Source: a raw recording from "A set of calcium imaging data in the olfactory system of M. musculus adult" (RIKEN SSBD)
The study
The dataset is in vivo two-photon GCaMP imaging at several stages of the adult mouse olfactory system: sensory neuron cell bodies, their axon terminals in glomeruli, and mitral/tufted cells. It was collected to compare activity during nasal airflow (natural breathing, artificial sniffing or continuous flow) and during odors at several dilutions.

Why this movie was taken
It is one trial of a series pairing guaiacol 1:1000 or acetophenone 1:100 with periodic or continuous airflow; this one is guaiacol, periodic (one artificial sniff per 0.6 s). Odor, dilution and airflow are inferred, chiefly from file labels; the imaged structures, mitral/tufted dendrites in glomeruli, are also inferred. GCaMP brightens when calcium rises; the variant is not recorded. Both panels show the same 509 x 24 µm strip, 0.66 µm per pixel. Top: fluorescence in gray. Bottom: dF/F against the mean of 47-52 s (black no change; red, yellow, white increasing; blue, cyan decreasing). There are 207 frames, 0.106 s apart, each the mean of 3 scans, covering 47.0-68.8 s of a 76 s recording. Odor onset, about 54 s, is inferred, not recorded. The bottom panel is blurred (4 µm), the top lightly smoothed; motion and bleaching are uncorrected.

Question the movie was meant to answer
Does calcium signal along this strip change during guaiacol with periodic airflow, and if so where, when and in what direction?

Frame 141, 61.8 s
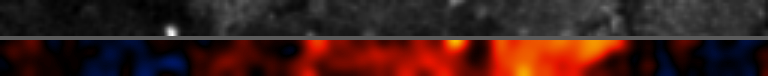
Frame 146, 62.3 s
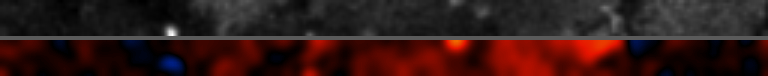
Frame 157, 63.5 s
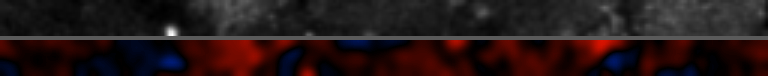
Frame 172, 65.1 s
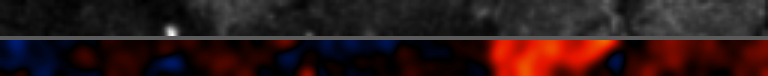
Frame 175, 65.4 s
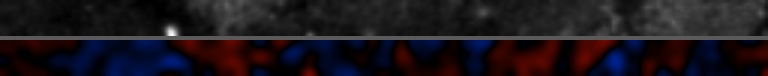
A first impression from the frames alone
The isolated 61.4-61.5 s volley and the later growing volleys have the same footprint. Seen: the single volley after the skipped sniff fills the territory with a sharp edge toward the middle territory and an oblique edge beneath the branched process. The 65.1-68.8 s volleys fill nearly the same outline, with the same internal strong points, whereas the odor response also recruited the border zone. Inference: both late events may share one cause. A receptor that detects traces of guaiacol would respond alone whenever concentration is low, so traces that fall, then return (valve leak, desorption from tubing or mucus), would link them without any plasticity. An excitable glomerulus driven by airflow would look alike too. This is the strongest rival to an after-effect and the notes do not connect the events this way.

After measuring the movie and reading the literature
One glomerulus fires again after guaiacol ends
In three of three guaiacol trials from one imaged field, a patch of mouse olfactory bulb (probably one glomerulus) fired a brief burst about one second after the odor, fell quiet, and then responded more and more for seconds, but the shared shape of the early and late activity does not show that they share a cause.

What cannot be settled comes first: odor at the nostril was not recorded and no guaiacol dilution series or receptor-axon imaging accompanies these trials, so the proposed cause, traces of guaiacol, is untested.

What is seen is clear. Guaiacol strongly drives two neighboring patches, probably two glomeruli. After the odor the middle patch only decays. The patch ending at the branched process misses one cycle, gives one volley at 61.4-61.5 s (0.98 to 2.76), falls almost silent, and from about 65 s answers each artificial sniff more strongly, reaching 2.35. Volley and later volleys match in outline and internal bright points (r = 0.97; texture 0.92), and the odor response reaches further into the border. The reader's description is right except that a response, probably not a sniff, was skipped: other territories keep pulsing in both periodic guaiacol trials.

Volley and growth occur in 3 of 3 guaiacol and 0 of 3 acetophenone trials, although acetophenone also drives this patch strongly. All are from one field. The growth under continuous flow is weak (0.25 to 0.49).

The shared footprint says little about cause. Acetophenone-trial activity in the patch has nearly the same texture (up to 0.84 against the late volleys, where volley and late match at 0.88). Much of it is probably fixed dendritic pattern.

Timing is more informative and cuts both ways. With pulsed airflow the volley falls at 2.04 and 1.98 sniff cycles after the last odor peak. With continuous airflow, where neighbors show almost no rhythm, the patch still bursts, so airflow pulses are unnecessary; but it does so at 1.71, 2.67 and 4.11 cycles, off the odor clock. That argues against leftover odor pulses and fits a rebound about one second after the last response. Later the continuous trial rises without sniff rhythm (0.012±0.018) while periodic trials show strong volleys (0.55, 0.54), as a steady trace, or an altered response to airflow, would give. The patch leads its neighbor at onset in 6 of 6 trials, more for acetophenone, so its lead does not show guaiacol sensitivity.

I put residual guaiacol behind both events at about 40%, a circuit after-effect at 33%, altered airflow gain at 17%; different causes for the two events are quite possible. The nearest paper I opened (PMC6597857) attributes small post-odor transients to incomplete clearance; lasting post-odor activity is also published, as suppression of odor-excited glomeruli. The silent cycle and delayed growth are what remain new. The likely source paper could not be read.

Scan averaging, blur, drift or excerpting cannot produce an event in one patch alone, but the excerpt hides how the growth ends. A photoionization trace at the nostril through 76 s would be decisive.

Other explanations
1. Bulb circuit after-effect (OFF or rebound activity), about 33%. For: silent first cycle, then burst; under continuous flow the burst comes about 1.03 s after the last odor peak and off the odor clock, as a rebound would; 3 of 3 guaiacol trials; lasting post-odor activity is published in M/T glomeruli. Against: that work reports suppression of ON-responders, and here an ON-responder is re-excited; no burst of this size in 3 of 3 acetophenone trials; the equally driven middle shows none.

2. Raised airflow or mechanosensory gain, about 17%. For: the late growth follows flow mode (2 pulsed, 1 steady), and its phase (244, 127 degrees) is nearer the clean-air phase (251, 143) than the odor phase (214, 96). Against: the volley needs no airflow pulse; sniffs continue through 62-65 s without such volleys; 0 of 3 acetophenone trials; the middle's airflow modulation falls after guaiacol (0.116 to 0.024, 0.106 to 0.011).

3. Two separate causes (for example rebound for the volley, trace or gain for the growth). Overlaps 1 and 2. The rhythm mismatch in movie 14 favors it; the footprint match does not exclude it.

4. Nasal metabolite of guaiacol, about 5%. For: odor-specific, delayed. Against: such responses are reported as delayed by fractions of a second and poorly inhalation-modulated; these begin about 5 s after offset and are strongly modulated.

5. Artefact, under 3%: drift is small, the middle is silent, both panels agree.

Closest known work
Nearest: PMC6597857 (passages read). Artificial inhalation and two-photon imaging of mitral/tufted cells; small transients just after odor 'likely reflect incomplete clearance'. Same: a transient just after offset. Left as new: a silent cycle before the burst, and growth from about 5 s after offset.

PMC13066794 (passages read): M/T glomeruli; post-odor activity lasting seconds, anticorrelated with the ON response. Same: lasting post-odor dynamics. Differs: ON-responders suppressed there, one re-excited here.

PMC3578271 (passages read): OFF responses in juxtaglomerular cells and about 2% of responding glomerular regions. Differs: here the same patch has a strong ON response and a growing late phase.

PMC4585128 (passages read): glomerular habituation after 30 s of odor, attributed to peripheral adaptation, lasting minutes; no regrowth in the passages read.

PMC13684750 (passages read): metabolite responses modestly delayed and poorly inhalation-modulated.

PMC13116878 (passages read): cites airflow-induced responses in about half of glomeruli; background only.

PMC9352350 (passages read): low concentrations activate one or few glomeruli; no guaiacol result in the passages read.

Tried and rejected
- Footprint as evidence of common cause: uninformative. With one estimator the 16-late texture matches the 16 volley at 0.88, but also acetophenone trial 12 late activity at 0.84, acetophenone odor responses at 0.71-0.84 (3 trials), and trial 15 late volleys at 0.88. Whole-outline match is less generic (acetophenone late 0.72-0.88 vs 0.96).
- Leftover clocked odor pulses as the source of the continuous-flow volleys: I first favored this; the clock test went against it (1.71, 2.67, 4.11 cycles).
- Onset lead as evidence of guaiacol sensitivity: dropped; it is larger for acetophenone.
- 'Unpulsed' late rise in movie 14: no 1.67 Hz rhythm, but irregular small peaks exist (66.05, 67.75 s); best fit 0.067 at 1.00 Hz, about its frame noise of 0.064.
- Pre-odor maps: outline r only 0.23-0.58 in periodic trials, dominated by the branched process; poor control.
- Ratio below the process for border recruitment: not discriminating (0.36 vs 0.37); gap and process ratios are better.
- A truly skipped sniff: not supported.
- Drift, repeated frames, saturation: not the cause. Drift in movie 9 reached 0.45 pixel.
- First continuous-trial phase fit picked a wrong frequency, replaced; a check's output was cut before movie 14's frame list, so its timing comes from checks.
- Data processing: 3-scan averaging (0.106 s) blurs onset by tens of ms and the 4 um blur softens edges of the dF/F panel, but neither makes a threefold event in one patch only. The excerpt stops at 68.8 of 76 s, so the end of the growth is unseen. Gamma inversion changes amplitudes slightly, not timing.

